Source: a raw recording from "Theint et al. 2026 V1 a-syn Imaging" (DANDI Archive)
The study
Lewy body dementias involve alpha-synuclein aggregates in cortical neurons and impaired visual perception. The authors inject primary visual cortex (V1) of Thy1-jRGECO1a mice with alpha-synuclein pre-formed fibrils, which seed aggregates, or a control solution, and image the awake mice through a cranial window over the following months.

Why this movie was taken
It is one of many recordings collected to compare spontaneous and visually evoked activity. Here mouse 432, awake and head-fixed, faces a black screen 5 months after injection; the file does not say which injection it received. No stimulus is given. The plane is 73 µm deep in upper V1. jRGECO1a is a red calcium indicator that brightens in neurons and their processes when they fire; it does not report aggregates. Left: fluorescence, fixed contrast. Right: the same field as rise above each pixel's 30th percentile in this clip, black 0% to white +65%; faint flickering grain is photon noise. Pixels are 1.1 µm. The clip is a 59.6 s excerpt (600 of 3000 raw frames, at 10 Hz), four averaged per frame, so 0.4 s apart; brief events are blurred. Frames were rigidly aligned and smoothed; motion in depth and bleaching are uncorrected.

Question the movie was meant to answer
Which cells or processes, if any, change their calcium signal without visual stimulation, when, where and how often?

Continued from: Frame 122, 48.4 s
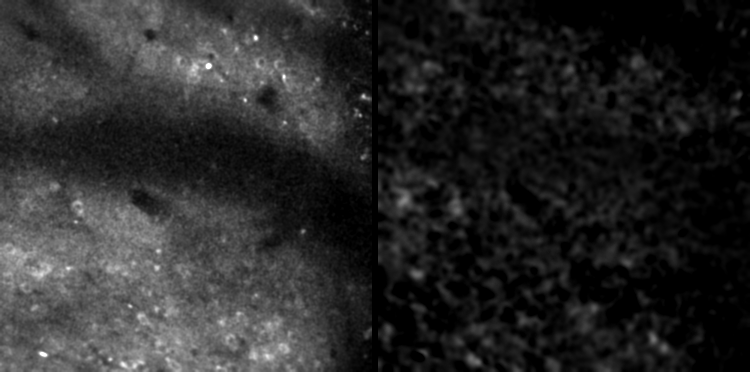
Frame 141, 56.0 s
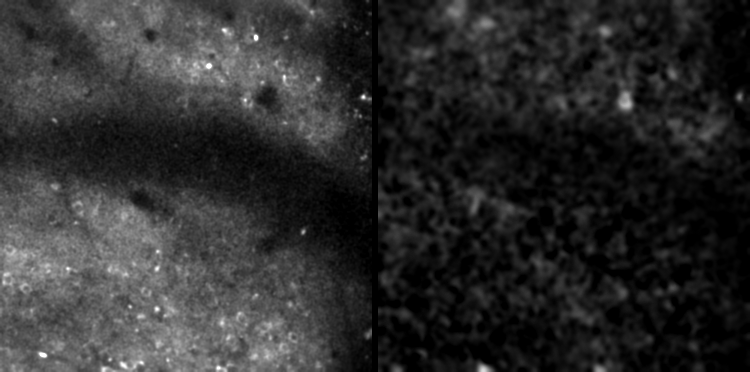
V1 firing narrows to a few recurring neurons, then shifts toward the tissue across the vessel. Against almost silent neuropil at 50.8 s, only a soma in the lower tissue and the ring-shaped soma just below the core across the vessel, the one that fired at 30-34 s, stand out. The lower soma is raised from 49.2 s, peaks at 50.0 s, dips and rebounds at 51.6 s, is weak by 52.0 s, raised again at 54.8 s and gone at 56.0 s. This recurrence at one place, between intervals of calcium clearance, suggests repeated bursts. The ring-shaped soma across the vessel peaks at 50.4 s and stays partly raised to 52.0 s.

A ring-shaped soma at the lower edge climbs from 51.6 s and is the strongest at 52.0-52.4 s, probably through an intense burst, while neuropil stays quiet. By 53.6 s nearly everything has faded.

At 54.8 s the tissue moves briefly, with dark edges beside structures across the vessel, so the rise of the source beside the dark gap there is doubtful. That source is weak at 55.2-55.6 s and clearly raised at 56.0 s, in a steadier plane, suggesting firing. Far-upper sources and patchy neuropil join it, consistent with local input.

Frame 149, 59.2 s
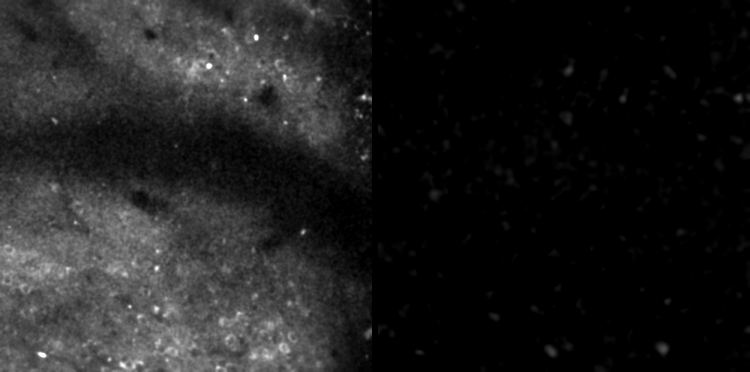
The shared rise peaks at 56.4 s, then V1 activity breaks into single-neuron transients as signal drains from the whole plane. Neuropil rises by about 9% at 56.4 s on both banks with the fixed structure unchanged, which favours shared input. The source beside the dark gap peaks with it and fades by 57.2 s, consistent with a burst followed by calcium clearance. Another at the vessel's edge brightens with a short, probably dendritic extension; its far end fades while its base stays raised to 58.8 s.

The ring-shaped soma at the lower edge rebounds to a peak at 57.6 s, probably by firing again. The soma toward the tissue edge, which also fired at 0.0, 1.6 and 46.0 s, is raised at 57.2 s and flashes at 58.0 s; a ring-shaped soma in the lower corner follows at 58.8 s and is weak by 59.2 s.

By 59.2 s even the noise grain has almost vanished because neuropil fluorescence has dropped about 6% within one frame, below its baseline. The fixed specks keep their brightness and the rings stay sharp, so loss of focus, bleaching or dimmer illumination does not explain it. A real lull in dendritic and axonal calcium is more likely. The recurring, separate somatic transients remain the best evidence for spontaneous firing.

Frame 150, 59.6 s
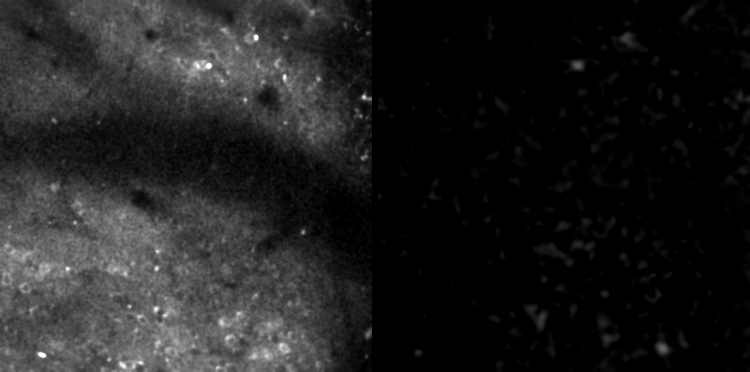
No clear new burst of firing appears in V1 in the last 0.4 s, and neuropil calcium stays in its lull. Fluorescence across the plane remains below its baseline, and only faint, crescent-like patches return across the lower tissue and at the vessel's edge, barely above the noise grain. They are too weak to read as firing, and the tissue shows no clear change of plane.

The ring-shaped soma in the lower corner keeps a weak signal, probably from a few more spikes, since calcium left from 58.8 s should have cleared by now; a second weak source along the lower edge fades. Across the vessel, the core source that was active at 13.2, 16.0, 37.6 and 40.0 s rises modestly, perhaps with a few spikes.

The clip therefore ends with sparse, weak activity. Separate somatic transients, many recurring at the same place, support spontaneous firing without a stimulus; their exact rates, and any effect of alpha-synuclein, cannot be judged here.

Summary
Excitatory neurons in upper V1 spike sparsely without a stimulus. Each burst lets calcium in through voltage-gated channels, jRGECO1a brightens, and the signal fades as calcium is cleared. In this mouse line the indicator halves in about 0.11-0.18 s after a response (PMC6181368), so many bursts vanish within one or two frames here, and slower, stepwise declines, as at 16.8-18.0 and 39.2-40.8 s, suggest firing that tapers off. Most of the minute consists of separate, staggered transients in single somata, with near-quiet spells around 3.2-4.4, 21.6 and 24.4-26.0 s. Two neurons below the vessel dominate from 41 to 46 s, overlapping at first and then parting company. Across the vessel, neighbouring somata and neuropil rise together at 37.2-37.6 s, probably through shared local input. Neuropil also rises across the whole field for under a second, notably at 13.2, 15.2, 16.8, 47.6-48.0 and 56.4 s, by about 6-12%. At most of these times the fixed specks and outlines hold their places, so shared input is more likely than motion. The tissue does move at 27-29.6 s, and more slightly at 35.6, 47.6-48.4 and 54.8 s, where changes are less certain.

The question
The movie answers this partly. Somata on both sides of the vessel change their calcium signal without a stimulus. At least 40 sites rise clearly above their surroundings, and most do so more than once. The cluster across the vessel holds three separate sources: one with processes, raised at 2.0-2.8, 6.4-8.0, 14.4-15.6 and 26.8 s; one about 9 µm away, at 4.8-5.6, 13.2-13.6, 16.0-16.4, 37.6 and 40.0 s; and a ring-shaped soma below them, at 29.6-34.8 and 50.4-52.0 s. The source beside the dark gap is active at 31.2-34.8 and 56.0-56.8 s, and a soma toward the tissue edge at 0.0, 1.6, 46.0 and 58.0 s. A few processes rise with nearby somata, and a neuropil patch beyond the gap rises repeatedly from 35.6 to 48.0 s. The busiest sites have roughly five to eight episodes in the minute, but exact rates are not answered: 0.4 s averaging merges bursts, and one minute is short. Nothing here shows an effect of alpha-synuclein.

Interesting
1. About six neurons across the vessel peak together at 37.6 s while most tissue below stays quiet. This could be a local ensemble sharing input. I am fairly confident of the co-activation, less so of its cause. Longer recordings could test whether the same cells group repeatedly.

2. At 16.8 s neuropil brightens by about 11% across the field while several active somata fall silent and a different one takes over. Two other spontaneous recordings in the dataset also show brief field-wide rises, some without structural change. Long-range or neuromodulatory input to layer 1 could explain this. Confidence that it is calcium is good, but its source is a guess. Recording pupil and running, with a calcium-independent structural marker, would test it.

3. Several compact specks stay bright from 0.0 to 59.6 s, through every neuropil rise and fall. They could be jRGECO1a accumulated in lysosomes, which is known in V1 neurons (PMC4846379) and in this mouse line (PMC6181368), or lipofuscin or other autofluorescent deposits. Their steadiness is clear, but their identity is a guess. A second emission channel, lysosome staining such as LAMP-1, and later histology, including phosphorylated alpha-synuclein, would test it.

